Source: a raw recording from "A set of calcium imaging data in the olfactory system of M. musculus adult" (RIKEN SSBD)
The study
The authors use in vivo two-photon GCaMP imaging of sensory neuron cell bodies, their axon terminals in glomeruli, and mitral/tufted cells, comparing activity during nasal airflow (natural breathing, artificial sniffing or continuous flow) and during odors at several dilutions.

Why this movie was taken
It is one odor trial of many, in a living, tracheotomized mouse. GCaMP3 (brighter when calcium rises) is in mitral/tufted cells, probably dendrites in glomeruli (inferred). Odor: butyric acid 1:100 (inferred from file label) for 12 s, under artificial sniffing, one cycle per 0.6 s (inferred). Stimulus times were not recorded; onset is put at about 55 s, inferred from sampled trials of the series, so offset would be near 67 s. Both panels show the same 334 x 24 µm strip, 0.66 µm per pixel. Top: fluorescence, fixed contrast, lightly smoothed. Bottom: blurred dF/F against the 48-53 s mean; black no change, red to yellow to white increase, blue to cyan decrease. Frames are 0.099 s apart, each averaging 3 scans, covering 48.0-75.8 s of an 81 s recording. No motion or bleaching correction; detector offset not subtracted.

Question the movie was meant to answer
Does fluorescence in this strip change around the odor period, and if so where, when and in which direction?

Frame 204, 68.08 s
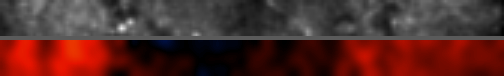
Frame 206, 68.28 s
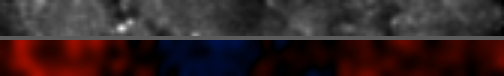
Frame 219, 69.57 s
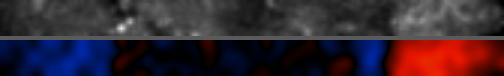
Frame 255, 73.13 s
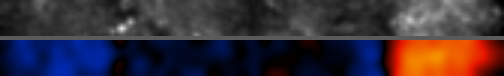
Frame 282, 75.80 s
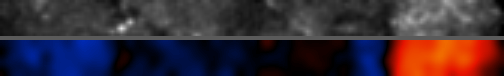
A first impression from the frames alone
Odor-excited glomeruli fall below baseline, and the larger one loses its sniff rhythm without recovering. Frames: both regions gave strong volleys until about 67.8 s, then sank below pre-odor level within about 1-2 s. The opposite territory stays about 15% low and the band about 11% low to 75.80 s, with no clear recovery. The opposite territory loses the weak sniff rhythm it had before odor, although its neighbour proves sniffing continues. The middle falls less and compact landmarks stay put. Because detector offset was not subtracted, the true fractional drop may be larger. Inference: postsynaptic inhibition, presynaptic GABAB inhibition of sensory terminals, or loss of tonic airflow-driven input. Lost rhythm plus a lower floor suggests that part of the resting signal came from ongoing sensory input.

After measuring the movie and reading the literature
Odor-excited glomeruli go quiet below resting level afterwards
In 4 of 4 trials from one imaged spot in the mouse olfactory bulb, two of three strongly smell-excited patches fell about 20-25% below their resting signal once the smell ended, and the larger one nearly stopped following the still-running artificial sniffs for the remaining 6-8 seconds; the cause is untested.

First, what is missing: no odor-free trial, no-sniff trial, drug, terminal imaging or reference dye was available, all four trials seem to come from one preparation, and the likely source paper could not be opened. The cause is therefore untested.

What is seen. When the inferred 12 s of butyric acid end, three odor-excited territories diverge. The left territory and the narrow band beside the dark gap sink below their pre-odor level in 4 of 4 trials (left 18-27%, band 20-25%). The right territory, equally or more excited, does so in 0 of 4 and pulses larger than before. In this movie the drops are 24-25% and 20-21%, more than the first reader estimated.

The left territory also nearly stops following the sniffs. In 3 s windows at 1.67 Hz its rhythm is 3-7% before odor (F 5.1 or more, 8 of 8) and 0.4-1.1% after (F 0.8-4.8, 8 of 8), so a faint residue probably survives. In the same frames the right and middle territories pulse in 8 of 8 windows, proving that the measure still works and sniffing continues. Against a wider claim: the band keeps some rhythm, the middle loses up to half of its own with little drop in mean, and 3 of 4 trials show slight recovery of the left floor.

Processing. Averaging three scans gives about six frames per sniff, enough for the rhythm, and treats both periods alike. Fixed contrast, gamma, clipping, repeated frames and drift do not produce the effect. The clip ends at 75.8 s, so how long it lasts is unknown; the detector offset makes the percentages lower bounds at best.

Meaning. Mean and rhythm falling together suggests that resting fluorescence contained ongoing sniff-driven activity. But removing the rhythm predicts only 11-18% of drop where 18-27% is seen, and little of the band's drop, so non-rhythmic activity or true inhibition must contribute. Fast inhibition from each right-hand volley is not visible; a slow form is not excluded. Published work finds mitral/tufted suppression usually matched by lower glutamate (PMC8059884) and prolonged-odor habituation to be peripheral (PMC4585128). These favour reduced input without proving it here.

Post-odor suppression of odor-excited glomeruli is already known in mitral/tufted dendrites (PMC13066794). What may remain new is the near-loss of odor-free sniff rhythm in one suppressed territory under artificial sniffing; I did not find it in the passages read. Decisive tests: matched odor-free trials, stopping sniffs before odor to find the no-input floor, and glutamate or terminal imaging.

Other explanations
Intrinsic or circuit post-excitatory inhibition of the mitral/tufted cells (recurrent or feedforward GABA, after-hyperpolarization), about 0.27. For: follows strong excitation; the drop exceeds that predicted from rhythm loss in 4 of 4. Against: nothing decisive; it would have to spare the right territory, excited equally or more.

Lateral inhibition from the overactive right territory, about 0.10. For: right activity grows while left stays low. Against: the left floor is already flat while the right still grows; right peak and left mean correlate inconsistently across cycles (0.72, -0.18, -0.13, 0.53; 8 cycles each); no clear antiphase dips. A slow, tonic form is not excluded.

Presynaptic GABAB or dopamine block of sensory terminals, about 0.08: a variant of reduced drive, not testable here.

Bleaching, photodamage, focus shift, blood absorption or pH, about 0.05 together. Against: sharp borders, flat pre-odor baseline, stable landmarks, middle only -3 to -5%, left/middle ratio back to 1.21-1.26 at the start of every movie (trial order inferred from file numbers). Blood absorption and pH need a reference dye, but alone do not explain rhythm loss (fractional rhythm also falls).

Sniffing stopped: rejected; right and middle still pulse in 8 of 8 windows.

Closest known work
Nearest: PMC13066794 (opened, passages read). Two-photon GCaMP6f imaging of mitral/tufted glomerular dendrites in awake mice; odor-excited glomeruli are suppressed after odor, ON and OFF patterns are anticorrelated, and the trace lasts many seconds. Same: tissue, compartment, sign, persistence. Differs: awake and freely breathing, 5 s odors; the passages read do not follow sniff rhythm. Left as possibly new: near-loss of the odor-free sniff rhythm in one suppressed territory under constant artificial sniffing.

PMC8059884 (passages read): mitral/tufted suppression nearly always accompanied by reduced glutamate input; mainly during odor.

PMC4585128 (passages read): after 30 s odor, responses are reduced for minutes through peripheral adaptation; tests later odor pulses, not resting level.

PMC8474650 (passages read): bulb contribution to adaptation; no post-odor undershoot in the passages read.

PMC7378796 (passages read): resting sniff-locking in sensory and mitral/tufted cells; no post-odor loss in the passages read.

PMC6597857 (passages read): clean-air inhalation responses in some tufted cells; incomplete odor clearance.

PMC4672005 (passages read): mitral/tufted adaptation across sniffs; nothing on post-odor rhythm in the passages read.

Patterson 2013 odor afterimage: seen only as a reference, not opened.

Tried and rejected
Global dimming or bleaching: rejected by left/middle ratio and landmarks. Drift: at most 0.3 decoded pixel along the strip. Display gamma: drop remains, and is larger when undone. Clipping at black or duplicate frames: none of importance. Rhythm loss as mere scaling with the lower mean: rejected. Fast sniff-locked inhibition from the right: no clear dips. Rhythm loss as a full account of the drop: fails in 4 of 4 left and 4 of 4 band comparisons. Band rhythm loss: not established. The odor-map versus drop-map correlation of -0.81 to -0.87 is mainly a between-territory difference and is not used as evidence of a graded relation.

